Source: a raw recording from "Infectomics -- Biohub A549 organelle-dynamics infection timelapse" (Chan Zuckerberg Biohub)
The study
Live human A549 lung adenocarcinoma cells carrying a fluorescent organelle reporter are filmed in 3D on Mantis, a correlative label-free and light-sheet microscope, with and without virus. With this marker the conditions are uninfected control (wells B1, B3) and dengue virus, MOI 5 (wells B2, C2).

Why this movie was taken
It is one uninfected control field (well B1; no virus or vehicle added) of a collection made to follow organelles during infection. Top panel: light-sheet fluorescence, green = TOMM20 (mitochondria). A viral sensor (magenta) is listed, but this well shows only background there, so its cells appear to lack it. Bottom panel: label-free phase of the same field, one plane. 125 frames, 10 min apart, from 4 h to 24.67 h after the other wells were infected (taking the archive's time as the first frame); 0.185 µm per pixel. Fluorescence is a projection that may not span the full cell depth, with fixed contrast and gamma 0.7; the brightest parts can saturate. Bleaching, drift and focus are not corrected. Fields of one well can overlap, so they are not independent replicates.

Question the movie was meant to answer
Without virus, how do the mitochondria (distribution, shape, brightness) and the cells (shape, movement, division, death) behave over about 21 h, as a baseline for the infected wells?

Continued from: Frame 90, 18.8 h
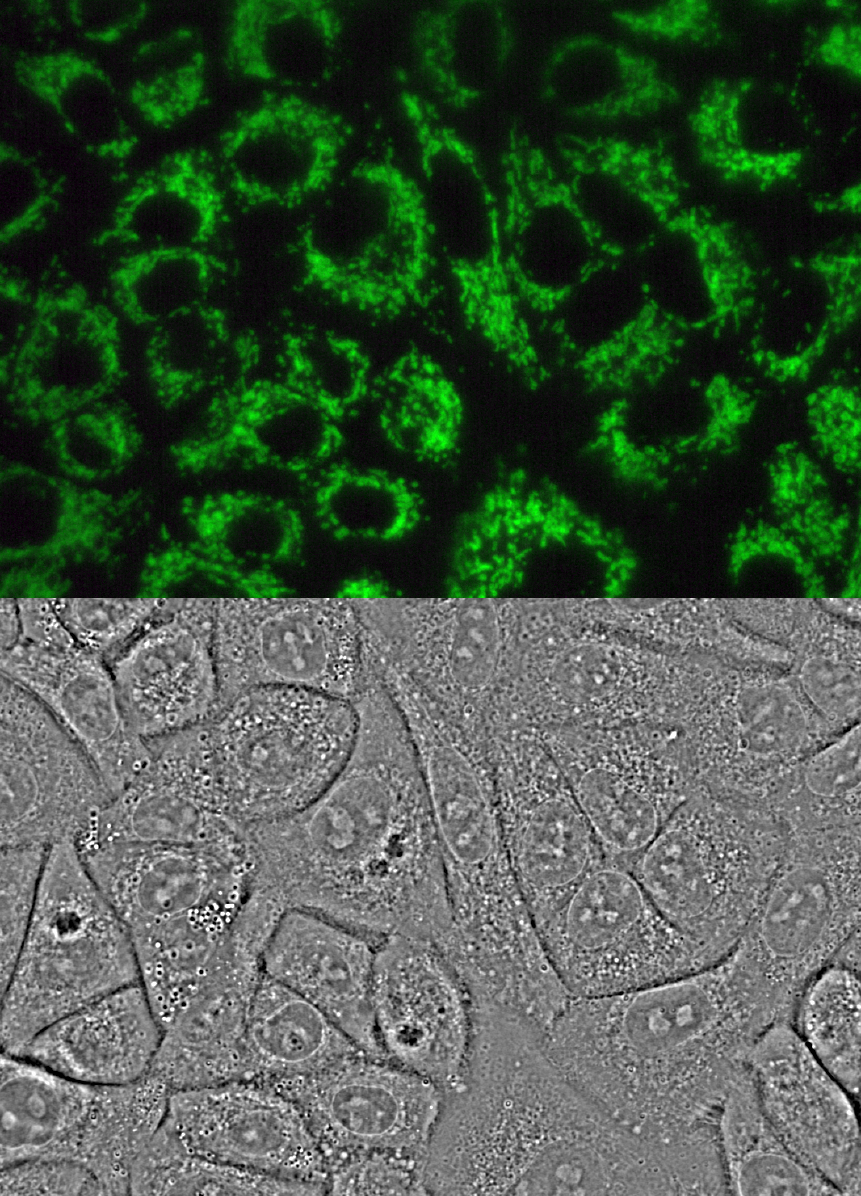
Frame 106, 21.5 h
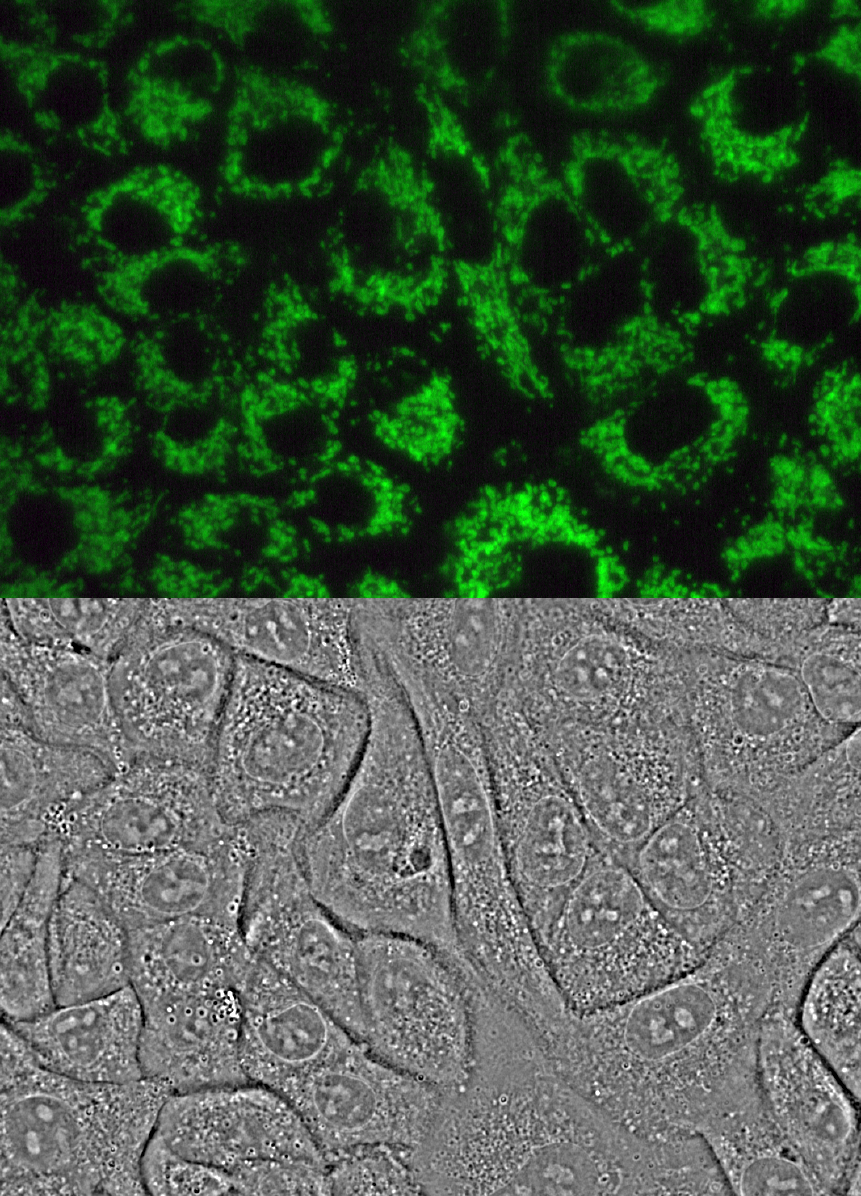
The triangular cell at the left has divided, a second example of a vacuole-bearing cell completing mitosis. Still flat at 18.8 h, it was a sphere at 19.3 h, its mitochondrial ring dispersed into short pieces, and two rounded bodies by 19.7 h. Its daughters are now two narrow, flat cells side by side, each with mitochondria; one forms a compact patch. The mother's large vacuole is not recognisable in either, so it probably shrank or broke up. A cell at the lower edge divides in the same hour: it is raised by 19.8 h, blebbed at 20.2 h and two bodies side by side by 20.3 h, each with its own mitochondria, although the edge cuts both.

In the earlier right-hand daughter, the inherited vacuole vanished by 19.5 h and the mitochondria packed into a dense mass on one side of its nucleus, perhaps drawn toward the microtubule-organising region. The vacuolated cell above cycles again: large at 19.7 h, small ones at 20.2 h, larger at 21.5 h.

Below the four-cell cluster, two mitochondrial patches have rejoined into a nearly closed ring without division, again showing reversible linking.

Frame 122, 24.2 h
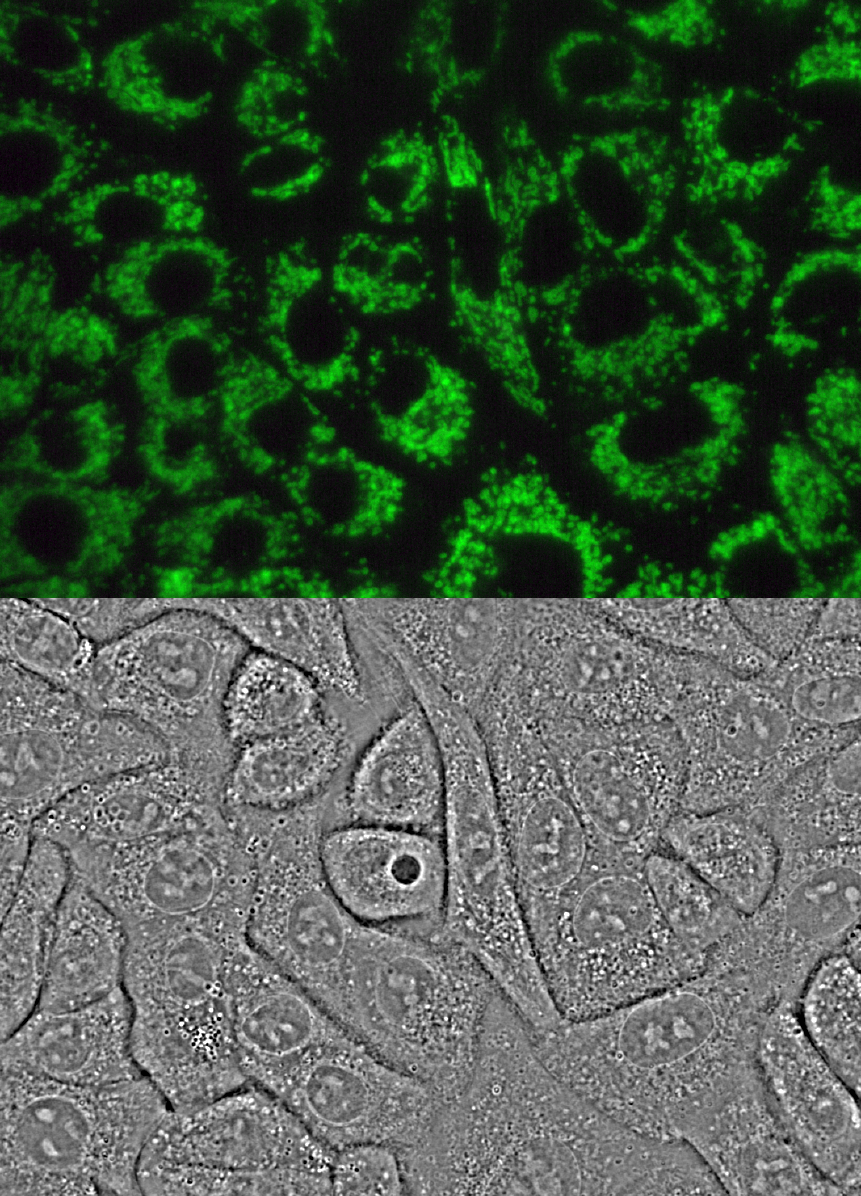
Three cells have divided almost together, including the vacuolated cell, the third such cell to complete mitosis. It and its upper-left neighbour were still unrounded at 22.0 h; both were rounded by 22.3 h, along with one of the four-cell cluster, and all three were pairs by 22.8 h. Their mitochondria dispersed into short pieces, then reached every daughter. The synchrony could be chance.

The vacuolated cell's lower daughter visibly inherits the vacuole, which grows into a sharply bounded sphere between 23.3 and 24.2 h. Her mitochondria now outline two holes, one around her probable nucleus and one around the vacuole, supporting displacement. Fluid uptake or endolysosomal fusion may drive this regrowth.

The cluster's daughters flatten first, remaking thin mitochondrial arcs; one sister's network abuts a neighbour's so closely that they look joined, probably by overlap. The other pairs remain raised over an hour after division, slower than the ninth pair, perhaps from crowding.

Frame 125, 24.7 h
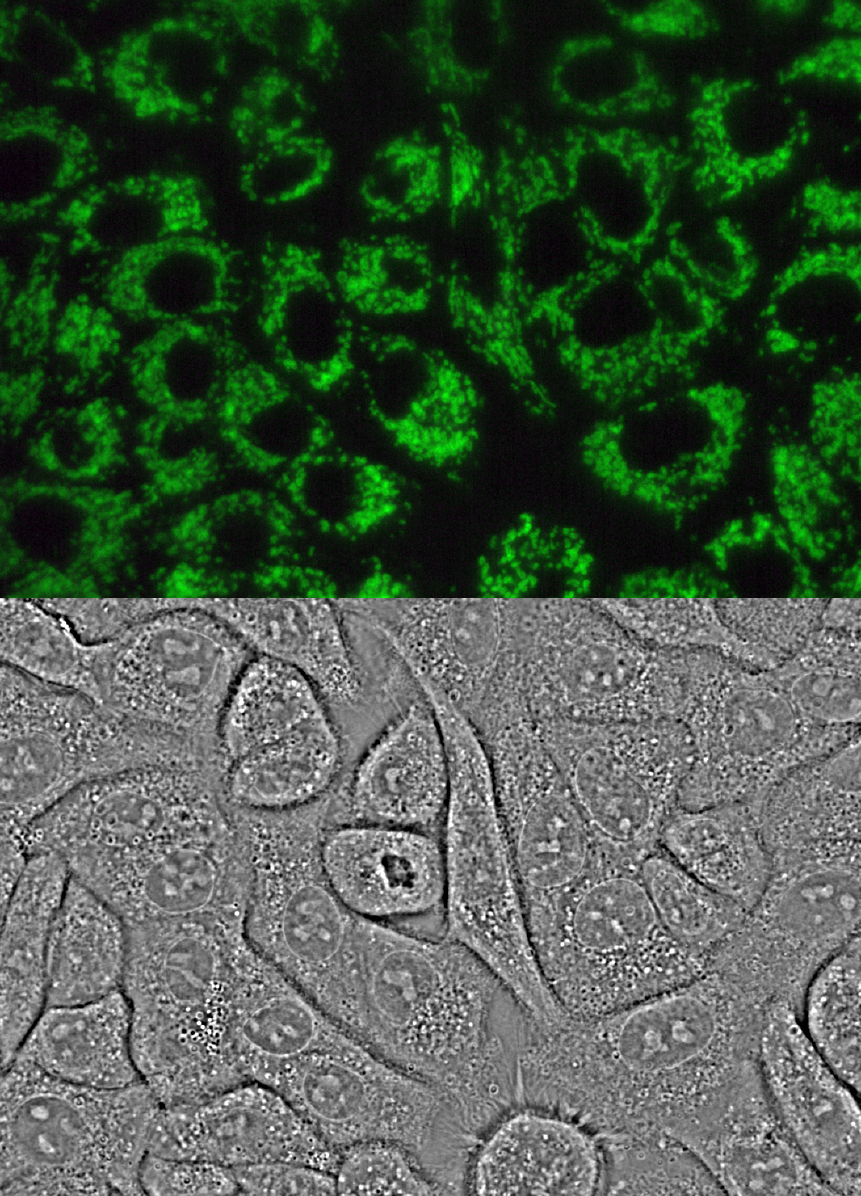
Another large, flat cell at the lower edge enters mitosis as the movie ends, and its mitochondria disperse before it rounds. At 24.2 h they arched around a broad nuclear area; by 24.3 h short, separate pieces filled that area while the cell was still flat, suggesting nuclear envelope breakdown and network release. By 24.5 h it was a sphere, and at 24.7 h it remains single, anchored by retraction fibres, with mitochondria mostly around a darker centre, perhaps occupied by the spindle and chromosomes. In other cells, Drp1-driven fission helps fragment mitochondria at this stage.

The daughter's inherited vacuole stops being a smooth sphere and becomes lobed and irregular by 24.7 h. It still covers about 20 µm² and mitochondria remain excluded from it, so it may be losing tension, budding or fusing, but it has not yet shrunk. The upper-left sisters now press together under one smooth outline. The cluster's lower sister forms her own mitochondrial loop, supporting overlap over fusion with her neighbour.

This virus-free baseline therefore includes continuing division, reversible mitochondrial rings and vacuole cycling, without clear death in this field.

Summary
A549 cells keep growing, migrating and dividing in a sheet that covers most of its gap by about 12 h and becomes more crowded. In interphase, mitochondria gather around the nucleus as crescents, bundles or rings, probably positioned along microtubules. At mitosis the cell rounds within 10–20 min, its mitochondria disperse as short pieces, and the daughters that can be seen receive some. Many daughters re-spread and rebuild a perinuclear network within about an hour; others (one sister from 10.0 h, the pairs from 17.5 and 22.8 h) take longer. I counted about 17 divisions, a few of them partly hidden, from 5 h to 22.8 h; three more cells cut by the field edges probably passed through mitosis (two at 5.0–5.8 h, one at 13.8–14.2 h), and another is rounded at 24.7 h. The clearest furrow was at 15.0 h. Between divisions, rings and strands opened and re-formed (10.3–13.7 h, 21.5 h). Vacuoles repeatedly swelled and shrank: inclusions present at 4.0 h faded by 5.7 h, one vacuole came and went at 7.5–8.2 h, and larger cycles followed from 11 h, displacing mitochondria; three such cells still divided. Interphase networks shorten gradually through the whole movie.

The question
The movie answers this partly. It shows the cellular baseline well: migration and gap coverage (4.0–12 h), continuing division (6.2, 10.3, 24.7 h) and no clear death. It also shows that perinuclear crescents, rings, one-sided clusters and vacuole-shaped holes in the network need no virus. The typical traced mitochondrial length in projection falls steadily from about 6 µm at 4–7 h to about 4 µm after 21 h, at similar sharpness, so any comparison with infected wells must be time-matched. Brightness is weaker as a baseline: mean TOMM20 signal within cells falls by about a quarter, but bleaching, cell height, limited projection depth and saturation cannot be separated from TOMM20 loss. One field cannot give rates or well-to-well variation.

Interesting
First, mitochondria shorten without virus. Two other uninfected fields of this well change as much (about 5.8 to 4.1 µm), including a much sparser one; a field of the other control well changes less (about 5.4 to 4.5 µm), and one dengue-well field changes like this one. Crowding or infection alone is therefore an unlikely cause, and dimming alone does not reproduce the change; light exposure, medium ageing or other slow imaging changes remain. I am fairly sure of the trend, not the cause. Unlit and medium-refreshed control wells, and Drp1 inhibition, would test it.

Second, vacuoles cycle over hours, can persist through mitosis and can be inherited by one daughter (17.5 h; 23.3–24.2 h, when it grew from about 11 to 20 µm²). They could be swollen endolysosomes or macropinosomes: in other cells, endolysosomal vacuolation can be reversible (PMC10803372), and macropinosomes shrink by ion efflux (PMC9203271). I am confident of the cycling, not of the identity. LAMP1 or dextran labelling, PIKfyve or V-ATPase perturbation and unlit controls would help.

Third, refractile droplets in the left-hand cells fall by nearly half, mostly before 14 h, whereas bright granules elsewhere more than double after about 16 h. Cells may consume, secrete, dilute or newly store lipid. Confidence is low, as migration and the single plane matter. BODIPY tracking by lineage, with lipase inhibition, could distinguish these.

